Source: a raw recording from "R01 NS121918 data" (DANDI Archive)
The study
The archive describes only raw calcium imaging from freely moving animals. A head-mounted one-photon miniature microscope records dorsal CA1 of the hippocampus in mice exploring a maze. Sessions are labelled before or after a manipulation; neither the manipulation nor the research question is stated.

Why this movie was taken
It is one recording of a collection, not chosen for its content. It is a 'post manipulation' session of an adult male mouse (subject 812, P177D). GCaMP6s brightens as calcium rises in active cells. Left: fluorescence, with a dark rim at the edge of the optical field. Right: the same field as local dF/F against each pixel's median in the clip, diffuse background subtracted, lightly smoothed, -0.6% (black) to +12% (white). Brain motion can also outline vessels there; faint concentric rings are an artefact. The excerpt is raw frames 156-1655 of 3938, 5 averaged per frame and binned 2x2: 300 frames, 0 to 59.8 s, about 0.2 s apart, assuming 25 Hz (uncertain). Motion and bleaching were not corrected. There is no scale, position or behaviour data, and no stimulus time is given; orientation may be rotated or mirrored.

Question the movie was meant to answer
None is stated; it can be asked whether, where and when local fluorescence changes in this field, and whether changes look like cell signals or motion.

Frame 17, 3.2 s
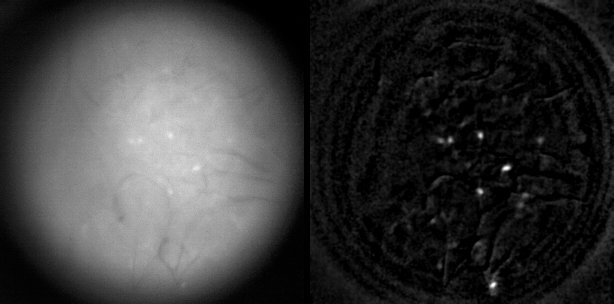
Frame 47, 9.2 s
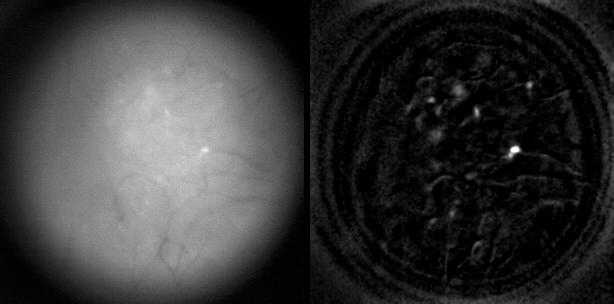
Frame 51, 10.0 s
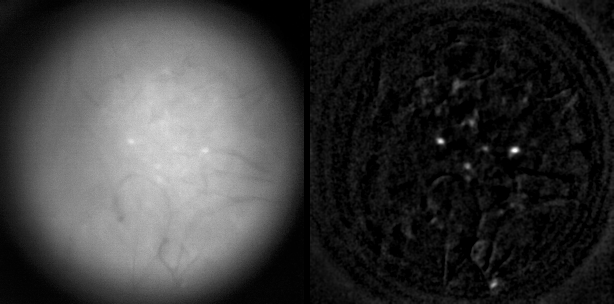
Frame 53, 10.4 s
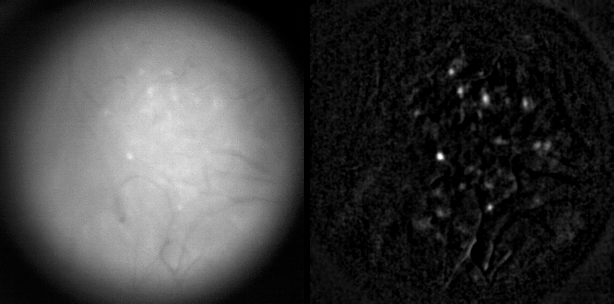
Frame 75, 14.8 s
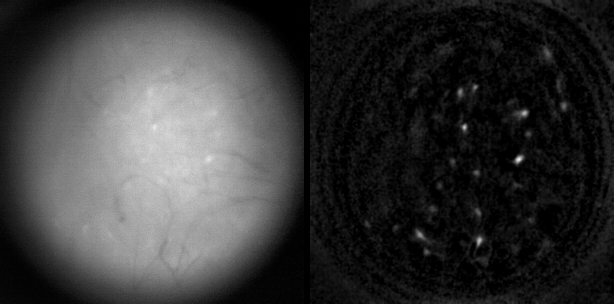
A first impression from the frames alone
A lower-edge cell lights up at the end of four successive quiet spells, often with a left-central partner. The lower-edge cell is bright at 3.2-3.4, 9.8-10.2, 16.8 (weakly) and 21.8-22.2 s, each time as a still, dim spell gives way to tissue movement. The upper left-central cell is also present at 3.2, 10.0 and 21.8 s, just before or at the start of a sequence. This could be a start-of-run or departure signal, or place cells with fields at a repeated stopping site such as a lap start; both are inference. Movement artefact is a concern because the spot lies by a vessel, but at 8.4 and 9.2 s the fork outlines look similar to those at 10.0 s and the spot is absent. It is also bright at 18.6 s, which is not a noted pause end, and does not obviously follow the later pauses.

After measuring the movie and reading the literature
A pause-end cell also fires during movement
One brain cell in a mouse hippocampus does flash near 5 of 10 pause ends in this minute, but it also flashes during movement and misses most later pauses, and its two cleanest pause-end flashes came with a many-cell activity pattern that occurred twice, so a dedicated "start" signal is not shown.

First, what could not be tested: there is no position, speed or remaining recording, so neither a place signal nor a departure signal can be proved.

The cell is genuine. After registration a compact spot beside the lower vessel fork brightens more than its surround and fades within a few frames. Part of the raw rise at 3.4 and 10.0 s is the field's glow returning, but the core rises further. Displacement accounts for 12% of its variance, and it stays dark while the tissue sits still from 8.0 to 9.6 s before lighting at 9.8 s.

The timing is partly right. Three of the four named events (3.2, 10.0, 16.6 s, the last weak) begin within a frame of movement resuming after clear stillness; the fourth, near 22 s, follows a glow dip with movement already under way. The stills hid the rest. The cell also fires at 5.8, 18.4 and 20.0 s in movement, 18.4 s being its largest event, and does little at 5 of 10 dip ends. Five of 10 against 1.3 expected gives p=0.003 at the best setting, but other thresholds and windows give 0.01 to 0.15, and speed-defined pauses 0.007 to 0.46. It is the best of 97 cells; corrected, p is about 0.3. The upper left-central partner is a very active cell, with 31 others coupled more strongly.

The population suggests a more ordinary reading. Leaving this cell out, activity of 148 cells around 3.2 and 9.8 s matches at 0.51, or 0.41 after removing displacement, speed, glow and mean activity. The nearby pair at 3.8 and 10.4 s is the best match in the minute (0.51 after removal), against a maximum of 0.31 in 200 covariance-preserving surrogates. Random halves of the cells agree, and similar population states predict this cell (r=0.385, p=0.016). Against this reading, the recurrence covers only two of the four pause ends, the order of cells is not exceptional, and the mid-movement window at 5.4 s resembles them only weakly once confounds are removed. The cell thus probably belongs to a recurring ensemble; that the mouse passed the same place is inference.

In the three other movies, from other animals, 0 of 3 has a pause-end cell surviving correction. All three show recurrence, though only against a lenient null.

Run-onset cells (PMC12712063), start-area place cells (PMC4942257) and state-gated place cells (PMC13400744) are published; the record holds no analysis. Nothing new is established. Frame averaging hides whether the cell leads or follows movement within 0.2 s.

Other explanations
(1) Movement-onset or departure cell, 12%. For: 4 of 4 larger glow-dip ends in the first 23 s (p 0.009-0.087 over four of the six settings, 3 of 4 at the highest threshold), onset within one frame of the jump at 3.0, 9.8, 16.4 s. Against: largest event (18.4 s) and 5.8 s come in movement; little or nothing at 5 of 10 dip ends; not significant after choosing the best of 97 cells. (2) Chance alignment of an active cell with hand-picked times, 20%. For: corrected p about 0.3, only 3 of 97 cells at p<=0.05. Against: ensemble similarity predicts the cell. (3) Place cell gated by arousal or state change, 5%: not separable without position. (4) Motion, vessel-edge or returning glow artefact, 3%. For: part of the raw rise is glow, and frames at matched position have mean signal up to 0.043. Against: core exceeds ring, 12% of variance, correlation with glow 0.18 and speed -0.05. (5) Repeated or spliced frames making the 3.2/9.8 s match, under 1%. No duplicates: 16% of pixels equal in frames 17 and 50. Their fine-texture correlation, 0.148, is however at the 99.8th percentile of non-adjacent pairs, as expected if the same cells and position recur; this corrects my earlier wording.

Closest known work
Nearest: PMC12712063 (opened at passages): 37.2% of CA1 pyramidal cells (PyrUp) rise rapidly at run onset in mice in a virtual-reality time/distance task. Same: CA1 activity tied to starting to run. Differs: many trials with measured running and spiking; here one cell, no behaviour, not exclusive to onsets. PMC4942257 (opened at passages): rat place cells over-represent the start box and stem and fire by route. Same: cells active as journeys begin. Differs: rats, known position. PMC13400744 (opened at passages): head-fixed mouse CA1 place cells fire more on passing from quiet to active immobility, inside their field only. Differs: whisker-defined state. PMC8775446 (opened at passages): miniscope imaging of CA1 place cells on a circular track; same preparation type, with tracking. Left as new after these: nothing established.

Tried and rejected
First detection missed the cell (field mask) and substituted (270,190); all 'A' figures of a check were discarded. A 2 s rhythm was checked with the right ROI: autocorrelation peaks at 0.21 near 1.8 s but does not continue at twice that lag beyond 0.03, so not claimed. The lower left-central cell (129,155) follows by 0.6 s (r=0.44; 0.67 in the first 23 s, 0.07 after), with 12 cells more strongly coupled. Clock: half-decay is 1.3 frames (0.26 s at 25 Hz) and 0.9-1.2 in the others, quick for GCaMP6s by general knowledge; the reference could not be opened, so seconds are loose. Independent-shift null was too lenient because it removes shared fluctuations; replaced for the main movie by the phase-randomised null. Processing: local subtraction, median baseline and saturation affect only the right panel, which was not used for the cell; 5-frame averaging and 2x2 binning cannot make a local flash, but hide order within 0.2 s, so whether the cell leads movement is unknown. The excerpt (1500 of 3938 raw frames) limits the test to 9-10 pauses.

